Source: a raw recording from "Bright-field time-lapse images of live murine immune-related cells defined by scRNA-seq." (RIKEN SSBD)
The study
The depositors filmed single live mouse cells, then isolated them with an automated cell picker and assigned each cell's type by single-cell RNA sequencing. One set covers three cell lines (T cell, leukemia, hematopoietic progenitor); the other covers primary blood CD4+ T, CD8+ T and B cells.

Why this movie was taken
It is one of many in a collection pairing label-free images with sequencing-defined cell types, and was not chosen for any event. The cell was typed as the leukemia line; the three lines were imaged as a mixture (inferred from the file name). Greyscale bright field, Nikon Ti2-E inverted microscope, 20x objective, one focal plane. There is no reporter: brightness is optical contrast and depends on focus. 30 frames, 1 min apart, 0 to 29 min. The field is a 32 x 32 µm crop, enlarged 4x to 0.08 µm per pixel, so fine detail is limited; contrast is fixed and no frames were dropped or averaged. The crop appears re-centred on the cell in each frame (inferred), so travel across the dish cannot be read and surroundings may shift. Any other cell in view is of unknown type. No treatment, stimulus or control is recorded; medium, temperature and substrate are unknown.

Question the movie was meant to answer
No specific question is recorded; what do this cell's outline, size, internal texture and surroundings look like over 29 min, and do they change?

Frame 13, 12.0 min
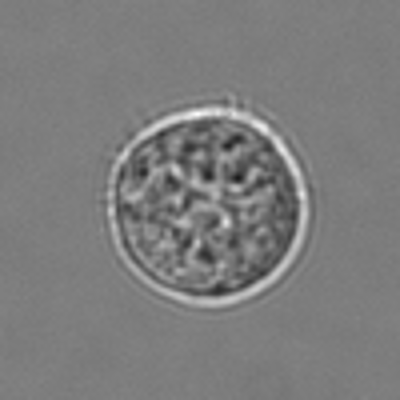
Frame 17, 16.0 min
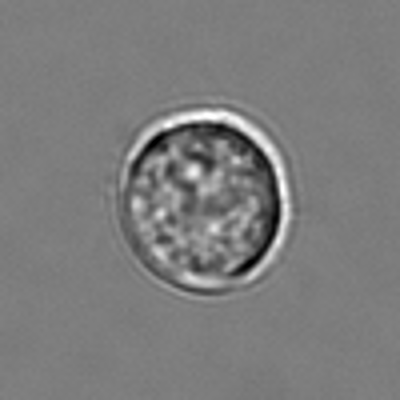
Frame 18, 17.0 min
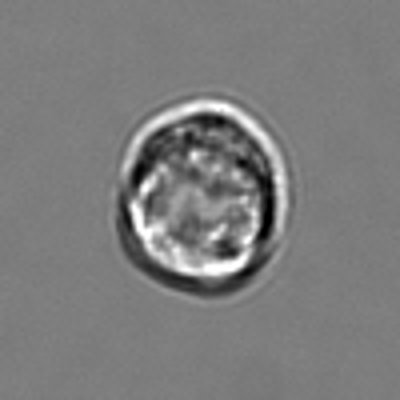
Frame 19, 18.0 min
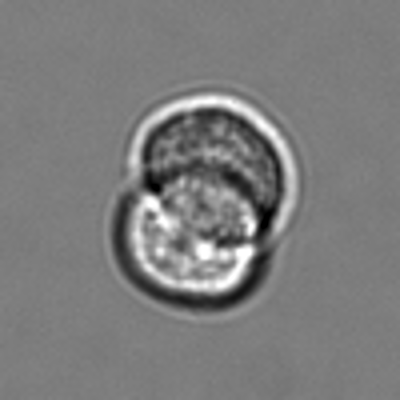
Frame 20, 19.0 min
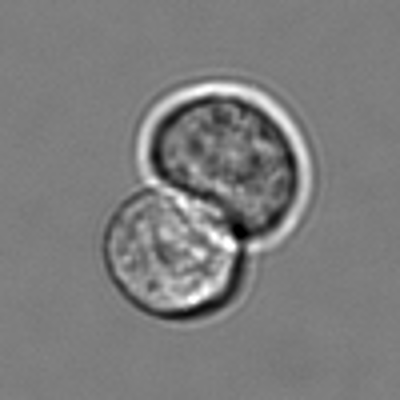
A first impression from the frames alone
Division apparently along the viewing axis, with the shrinking outline explained by elongation. Seen: the outline falls from about 15.3 to just under 14 µm over 12-16 min, the rim splits into two outlines of opposite contrast at 17, and two lobes slide apart at 18-19. Inference: a constant-volume sphere narrowing that much and lengthening along one hidden axis would become roughly 18-19 µm long, close to the 18-20 µm pair then revealed. That agreement supports elongation over volume loss, although halo and tilt make it approximate. Such a cell would be easily misread as shrinking or apoptotic in flat images.

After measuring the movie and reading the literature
A leukemia cell divides end-on, seeming to shrink
One round mouse leukemia cell divided nearly along the camera's line of sight, its outline narrowing by about a tenth before two stacked daughter cells toppled into view; hidden lengthening is the likeliest reason, but a focus effect and a small true volume loss could not be excluded.

Three tests would settle the mechanism, and none can be run here: a z-stack for hidden length, DNA label for the plate, dry mass or 3D volume for constancy. The one related test I could run came out against a simple size reading. Before the fall, outline diameter already followed the fraction of dark rim (Spearman -0.77, 13 frames), and that trend predicts the diameters at 13-16 min within 1.5 SD in 4 of 4 frames. Because tilt and elongation would change the rim too, this leaves the cause open rather than refuting elongation.

What is seen is clear, in one cell. The outline narrows 8-10% from 12 to 15-16 min under three edge definitions. Its left and lower-left rim fades from 12 min, and by 17-18 min the lower rim is dark while the upper is bright, as expected of two bodies on opposite sides of focus. Caliper length then rises from 15.7 to 20.3 µm at 19 min and about 23 µm at the end, leaving two smooth cells. This is a division nearly along the viewing axis, already somewhat tilted.

The first reader missed a feature that supports the axis. In 10 of the first 11 frames the interior carries spokes around the centre (p<=0.01), strongest at 4, 5 and 9 min; 1 of the last 6 frames before the split passes. In two round progenitor cells 0 of 60 frames pass. The spokes lie mostly 1.4-4.3 µm from the centre. I infer a metaphase plate viewed from a pole; an optical pattern or spindle aster is possible, and contrast is highest in the two strongest early frames.

A hidden second cell is unlikely: the daughters hold 0.78-1.14 of the mother's volume. That spread cannot exclude the 10-20% anaphase deswelling reported for mouse L1210 leukemia cells (PMC6534395), worth 3-6% of diameter. The claimed length agreement is not evidence: predictions span 17-20 µm, and the revealed length is still climbing, tilted and minutes later.

I hold elongation as the main cause at about 0.65: the lobe seen at 18 min is truly narrower (11.9 x 13.0 µm) than the 15.3 µm mother, as division requires. Constant volume is not shown. No other movie of five opened contains a division, and the record and searches give no source paper. Elongation at anaphase is known; what remains is one example seen end-on, useful as a caution for label-free classifiers.

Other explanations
1) Focus or tilt shifting the apparent rim: contributes about 0.5, main cause about 0.2. For: baseline correlation -0.77, and the fall lies within its extrapolation in 4 of 4 frames. Against: three edge definitions agree; lobes are truly narrower later; the extrapolation goes beyond the baseline rim range at 14-16 min; tilt and elongation can themselves change the rim.
2) Anaphase deswelling: contributes about 0.5, main cause about 0.1. For: reported 10-20% swelling reversed in anaphase, worth 3-6% of diameter. Against as sole cause: 10% of diameter would be 27% of volume for a sphere. Summed daughter volume is 0.78-1.14 of the mother by edge definition, too loose to detect it.
3) Second cell hidden beneath at 0 min: about 0.03. Against: volume budget near one, not two; single round outline.
4) Apoptotic shrinkage: about 0.01. Against: two intact smooth cells at 29 min.
5) In-plane division that tumbled before 17 min: about 0.05. Against: no in-plane furrow at 12-16 min; with 1-min sampling a fast tumble between frames is not fully excluded.
6) Radial texture is an optical pattern of a thick round cell, or a spindle aster rather than chromosomes: about 0.3. For: no DNA label; strength may depend on focus. Against: confined to a central zone, absent in 2 round controls (smaller, another line).

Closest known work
Nearest: PMC6534395 (opened), mouse L1210 leukemia cells by resonator and on-chip bright field: round to the metaphase-anaphase transition, then overlapping spheres, then doublets; elongation in anaphase; 10-20% mitotic swelling reversed in anaphase. Same: round suspension leukemia cells elongating at anaphase. Differs: flow channel, no end-on view or apparent shrinkage in the passages read. Left as new: only one cell seen end-on in unlabelled single-plane images.
PMC2198941 (opened): adherent BSC1 cells lose about 30% of volume by metaphase and recover by late cytokinesis; the opposite sign, another cell type.
PMC4323648 (opened, passages): spindle tilt in z in HeLa cells, 4.8 degrees control and 16.0 degrees after knockdown; adherent, not near-vertical.
PMC7678858 (opened, passages): phase-reconstruction errors in suspended and mitotic cells; a different effect.
PMC6959978 (abstract only): telophase correction of division axis in epidermis; superficially like the toppling.
PMC1829369 (id): could not be opened.

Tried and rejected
Length agreement as proof of constant volume: rejected. Predicted length is 17.3-19.2 µm from the 15 min width and 18.2-20.0 from 16 min. The pair passes 18.3 and 20.3 µm at 18-19 min while tilted and reaches 22-23.5 later, so 18-20 µm is one point on a rising curve at a later stage. With 10-20% swelling reversed, the 16 min outer prediction is about 16.6-18.2 µm, which these data cannot separate.
Narrowing as size change independent of focus: tested and not established.
Fits not used: 16 min bright-rim peak fit; peak-edge daughter fits in frames 27-28 and lobe fits in frames 18 and 20 (large residuals or implausible axes). The blurred area mask of a check was replaced by edge fits.
Could processing produce it? The 4x enlargement cannot create two bodies, and no frames were averaged. Re-centring moves the cell, not its diameter. Single-plane projection does hide length and overlap, and is the reason the cell looks as if it shrinks. Enlargement and the 0.32 µm native pixel limit the fine radial texture; saturated pixels are under 0.5% of the frame.

